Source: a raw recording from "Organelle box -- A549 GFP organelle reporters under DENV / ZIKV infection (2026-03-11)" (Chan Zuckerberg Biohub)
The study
Live A549 human lung adenocarcinoma cells, each well carrying one GFP-tagged organelle marker, were imaged in 3D every 6 h on a spinning-disk confocal in two uninfected wells, a Dengue-virus well and a Zika-virus well. The collection allows organelles and cell shape to be compared between conditions.

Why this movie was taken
It is one of 17 uninfected control fields for the LAMP1 marker (wells A2 and B2; this one is B2), alongside 9 Dengue and 9 Zika fields. No virus is present. Left panel: GFP-tagged LAMP1, a lysosome marker, in grey. Right panel: label-free phase of the same field, one plane. Scale 0.353 µm per pixel. Only 4 frames, at 0, 6, 12 and 18 h after the first frame; cells may move, divide or detach unseen between them. GFP is a maximum projection that may not span the whole cell depth, reduced in size and shown with gamma 0.7 and fixed contrast; the brightest parts can saturate. There is no correction for bleaching, drift or focus, and no nuclear or membrane channel is shown. Fields of one well may overlap and are not independent replicates.

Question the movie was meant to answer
In uninfected cells, what do the LAMP1 signal, cell shape and cell number look like over 18 h, and does any of them change, as a baseline for the infected wells?

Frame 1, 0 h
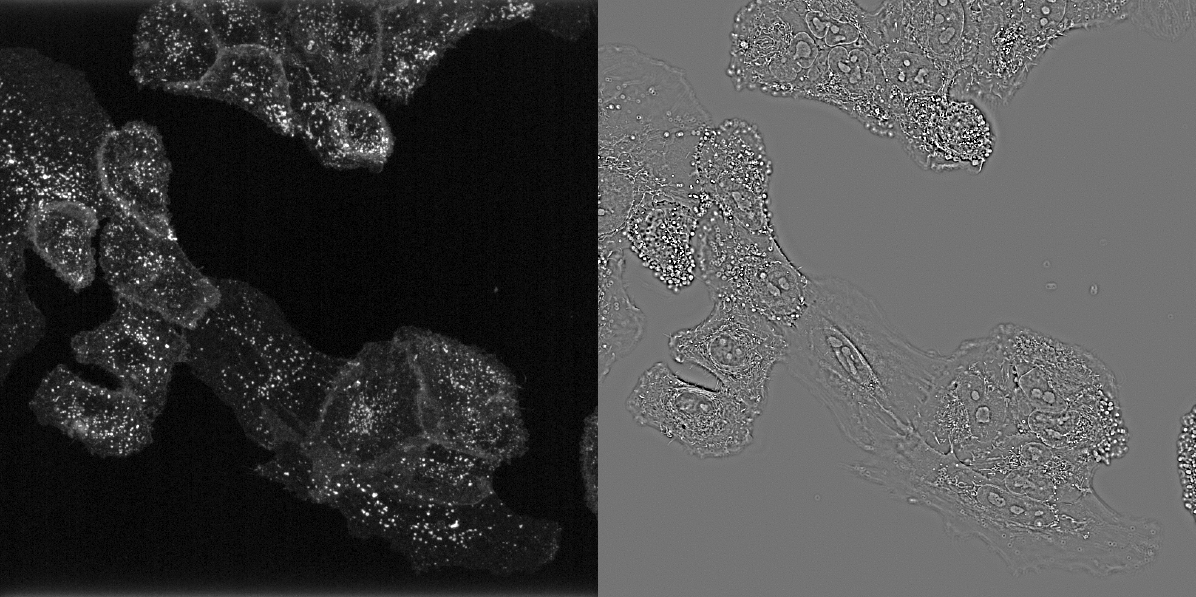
These A549 lung carcinoma cells grow as an epithelium-like culture, and LAMP1-GFP marks the lysosomes and late endosomes where they digest endocytosed and autophagic cargo. LAMP1 is a heavily glycosylated protein of the limiting membrane. From other work, new LAMP1 leaves the Golgi and reaches lysosomes either directly or, for the most part, by way of the plasma membrane [PMC13193097], while motors carry lysosomes along microtubules between the cell centre and periphery. With no virus present, the field will show how much lysosomes, cell shape and cell number vary on their own over 18 h.

At the start, the cells are attached and sub-confluent, in islands and a connecting chain with free space to spread into. Every well-seen cell holds many separate LAMP1 puncta, scattered through the cytoplasm and often denser near the nucleus, with no single collapsed cluster. Fainter LAMP1 outlines the cell borders, probably a surface pool seen more strongly where membranes stand upright or overlap in the projection.

Shape already varies: broad, thin cells with dim diffuse signal lie beside compact, thicker ones whose margins are beaded with refractile bodies in phase. LAMP1 follows a scalloped edge there, so the marginal beads are probably small surface blebs or ruffles; the granules deeper inside could be vesicles or lipid droplets. Nuclei with clear nucleoli indicate interphase in most cells. One compact, granular cell at the edge of the upper island could be rounding, but a single frame cannot say why.

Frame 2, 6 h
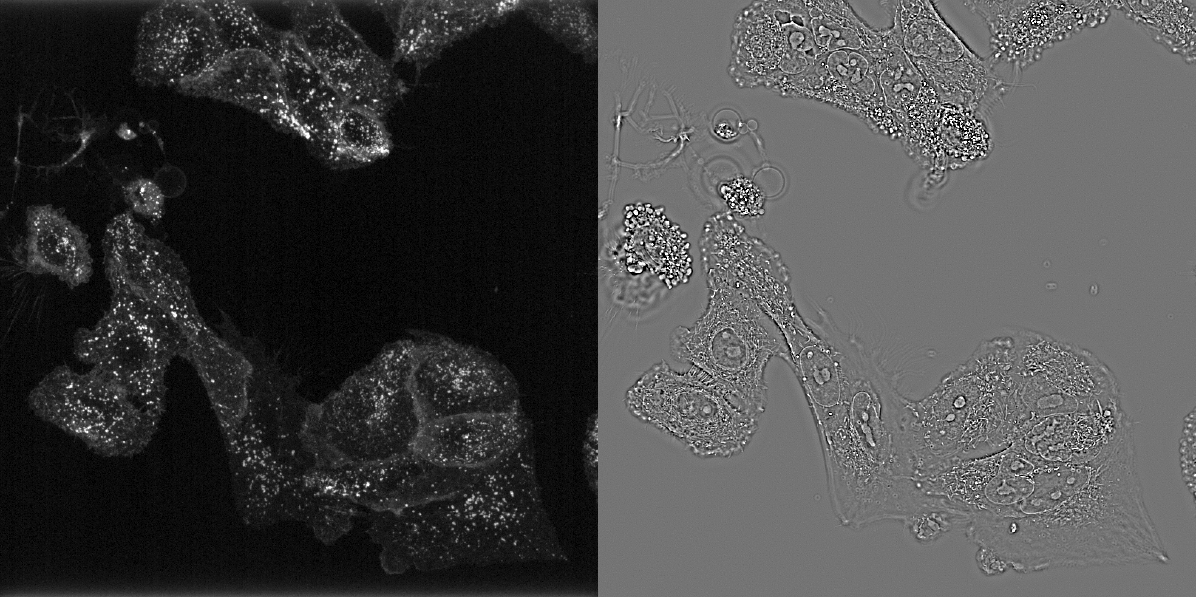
Uninfected cells are rearranging their contacts, and at least one has probably died. Both the broad, thin cell beside the chain and the topmost cell of the chain are gone. Two small granular bodies, the larger about 14 µm across and full of puncta, sit within the topmost cell's old footprint and carry clear, balloon-like blisters up to about 11 µm wide. This suggests membrane blebbing and fragmentation of a dying cell, most simply that one, but the 6 h gap hides the sequence. Branched LAMP1-bearing strands, probably retraction fibres, remain where the broad cell was attached; that cell may have migrated off the field or died too. Its compact neighbour survives, now isolated, with fine fibres beside it that either cell could have left.

Elsewhere, the next chain cell has elongated along the thin bridging cell, its nucleus shifting about 30 µm in that direction. The cleft between the two lowest chain cells has largely closed, the lower island has broadened a lamella dotted with puncta, and the upper island has begun to split. Attached cells keep separate, scattered lysosomes, so their shape changed without obvious lysosomal collapse. The granular cell on the upper island is still compact, which makes brief mitotic rounding less likely.

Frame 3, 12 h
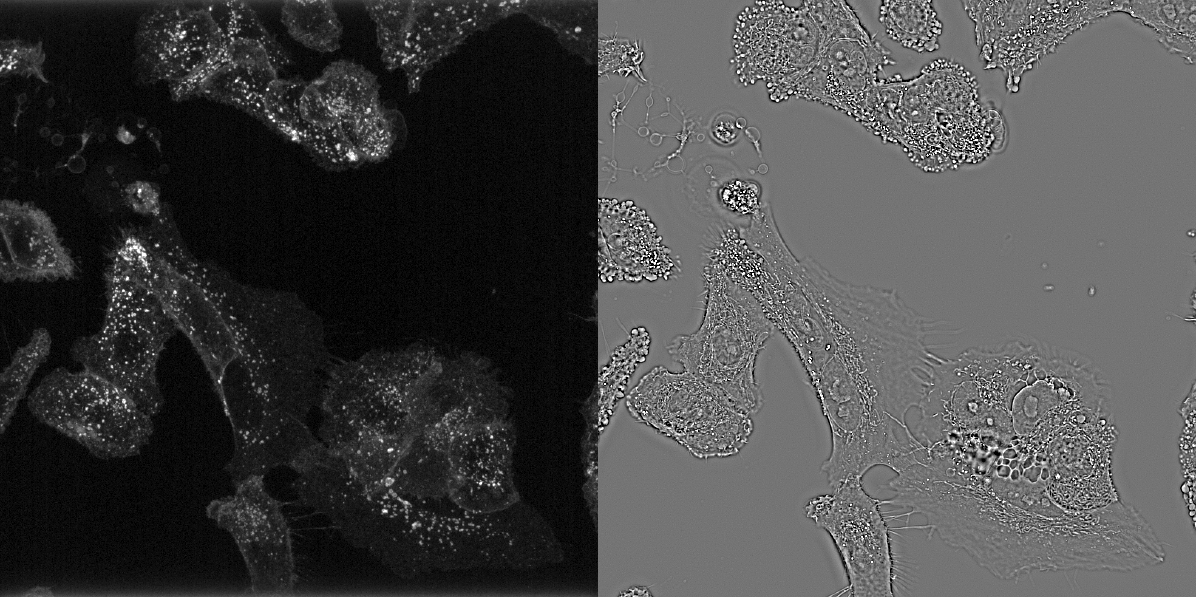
Without virus, the cells keep migrating and respreading, and individual cells redistribute their lysosomes. A bridging cell has extended a broad, thin lamella toward the lower island and a second sheet up to the larger blebbed body; its LAMP1 puncta stay nearer the cell body, leaving most of the new membrane dim. The elongated chain cell lying along it has packed many puncta into its narrow upper tip, which has drawn back several micrometres and is fringed with fine fibres. Microtubule transport combined with narrowing of a retracting end could do this, though overlap with the neighbouring chain cell could add brightness.

A spindle-shaped cell now lies below the chain, with fibres stretched toward the island. It may have pulled away from it or entered across the nearby field edge.

In phase, the island has acquired packed vacuole-like bodies about 2–6 µm wide, with a few more beside a neighbouring nucleus. They lack clear LAMP1 rims, so swollen lysosomes are not established, and fluid pockets between cells are also possible. The isolated compact cell now contains a straight, membrane-like LAMP1 line, possibly a border after division. Both blebbed bodies persist and the abandoned strands carry hollow, LAMP1-rimmed beads about 3–6 µm wide. These exceed or sit at the top of the reported migrasome range of 0.5–3 µm [PMC11473597], which fits swelling remnants better without excluding migrasomes.

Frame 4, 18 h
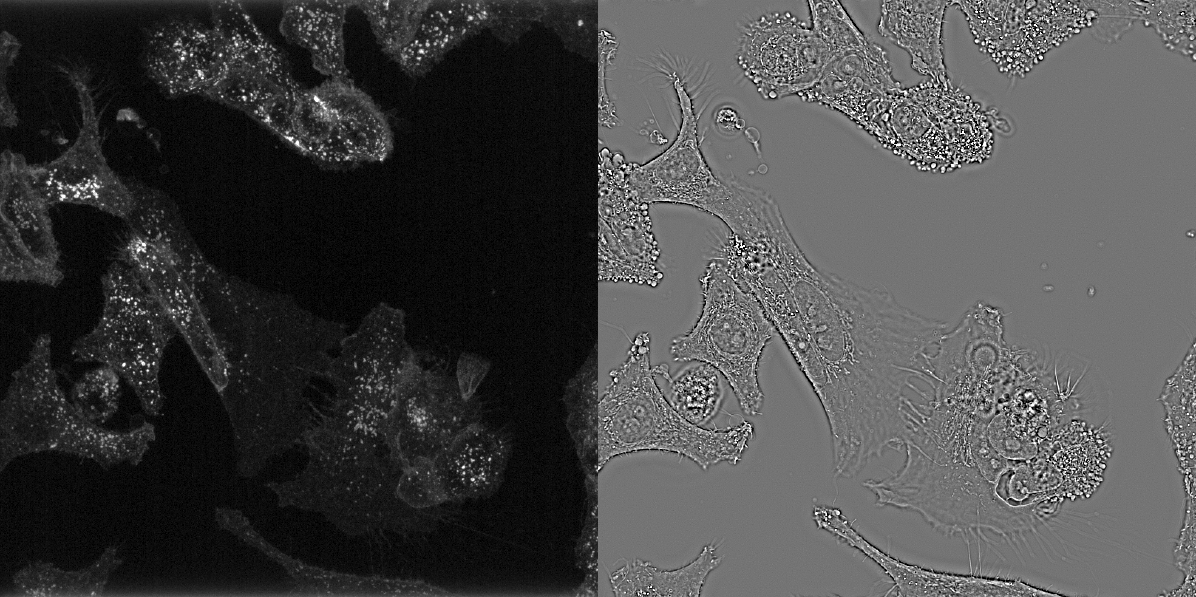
Uninfected cells keep trading neighbours, and LAMP1 remains punctate while its arrangement varies from cell to cell. A cell with a long, fibre-tipped process now links the isolated compact cell or pair to the bridging cell; it probably migrated from the nearby field edge. Its lysosomes crowd beside the nucleus, as net dynein-driven inward transport could produce, so clustering alone is not evidence of infection. The bridging cell has advanced the same way, its nucleus moving about 25 µm, while the narrow cell along it keeps its lysosome-rich tip.

The lowest chain cell appears to have rounded, with puncta around a dark centre; mitosis, detachment or early death remain possible. Beside it, a newly spread cell is probably the narrow one seen at the field edge before, since its beaded tip sits in the same place. The lower island has withdrawn its outer lamella, leaving retraction fibres; the row of coarse lysosomes in that cell is no longer seen, and the packed vacuoles have given way to irregular bodies. The larger blebbed body is gone and spreading cells cover its site, so it may have been displaced or engulfed unseen; the smaller one persists.

The upper island's granular cell stays attached, so granularity alone did not predict death. Over 18 h, LAMP1 brightness per cell area has fallen by roughly a quarter to a third, as it does in other uninfected fields; bleaching, thinning of spread cells or real loss could each contribute. Traffic across the edges prevents a reliable growth estimate.

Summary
In these uninfected A549 cells, LAMP1-GFP marks late endosomes and lysosomes. From other work, motors move these organelles along microtubules while adhesion and actin remodelling reshape the cell. At 0 h, well-seen cells hold many separate puncta, and fainter LAMP1 outlines their borders. By 6 h, a broad, thin cell and the chain's topmost cell have gone. LAMP1-bearing strands mark the first; two blebbed granular bodies lie where the second stood, so that cell probably died. The lower island has broadened a lamella and the upper one has begun to split. By 12 h, a bridging cell has spread broad sheets with few lysosomes, the lower island is vacuolated, and lysosomes crowd one tip of the narrow cell beside the bridging cell. By 18 h, a newly arrived elongated cell clusters its lysosomes beside its nucleus, a chain cell has probably rounded, and the lower island has withdrawn its outer lamella. LAMP1 thus stays punctate while slowly dimming, and contacts, spreading and lysosome position change cell by cell.

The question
The movie answers this partly. LAMP1 is punctate in all four frames, with no general collapse; the most striking local clusters appear at 12 and 18 h. Its brightness per cell area falls by roughly a quarter to a third over 18 h. Three other uninfected fields, from both wells, fall by 22–39%, and one Zika and one Dengue field by 15–19%, so dimming is part of the baseline. Bleaching, cell thinning and changed LAMP1 amount cannot be separated here. Cell shape clearly changes in every interval. Cell number is unresolved: cells cross the edges, probable death is seen at 6 h, and no division is caught. Cells cover about half of this field throughout, whereas coverage rises in the other three uninfected fields. Blebbing, vacuoles, rounding and clustered lysosomes therefore occur without virus, so infected wells need their frequencies compared across independent wells.

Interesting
1. The lower island gains packed vacuole-like bodies, about 2–6 µm wide, at 12 h, replaced by irregular bodies at 18 h, without clear LAMP1 rims. They could be macropinosomes, other swollen endosomes, engulfed material or fluid pockets between cells. The bodies are fairly certain; their identity is not. Dextran uptake with EEA1, RAB7, membrane and lipid-droplet staining, imaged every few minutes, would separate these.

2. The strands left at 6 h carry LAMP1 and by 12 h bear hollow beads about 3–6 µm wide. They could be degenerating remnants or retraction fibres bearing migrasomes, which would favour a cell that migrated away. Migrasomes are reported at 0.5–3 µm [PMC11473597], so swelling remnants fit the larger beads better. The beading is clear, its meaning uncertain. TSPAN4 labelling with a death dye and frequent imaging would test this.

3. Lysosomes crowd the narrow cell's tip at 12 and 18 h, and the nuclear side of the elongated cell at 18 h, while neighbours keep them scattered. This could reflect polarity, a retracting rear, local nutrient signalling or simple geometry. Clustering is fairly certain, its cause a guess. Microtubule and centrosome labels, plus dynein or ARL8 perturbation, would help.

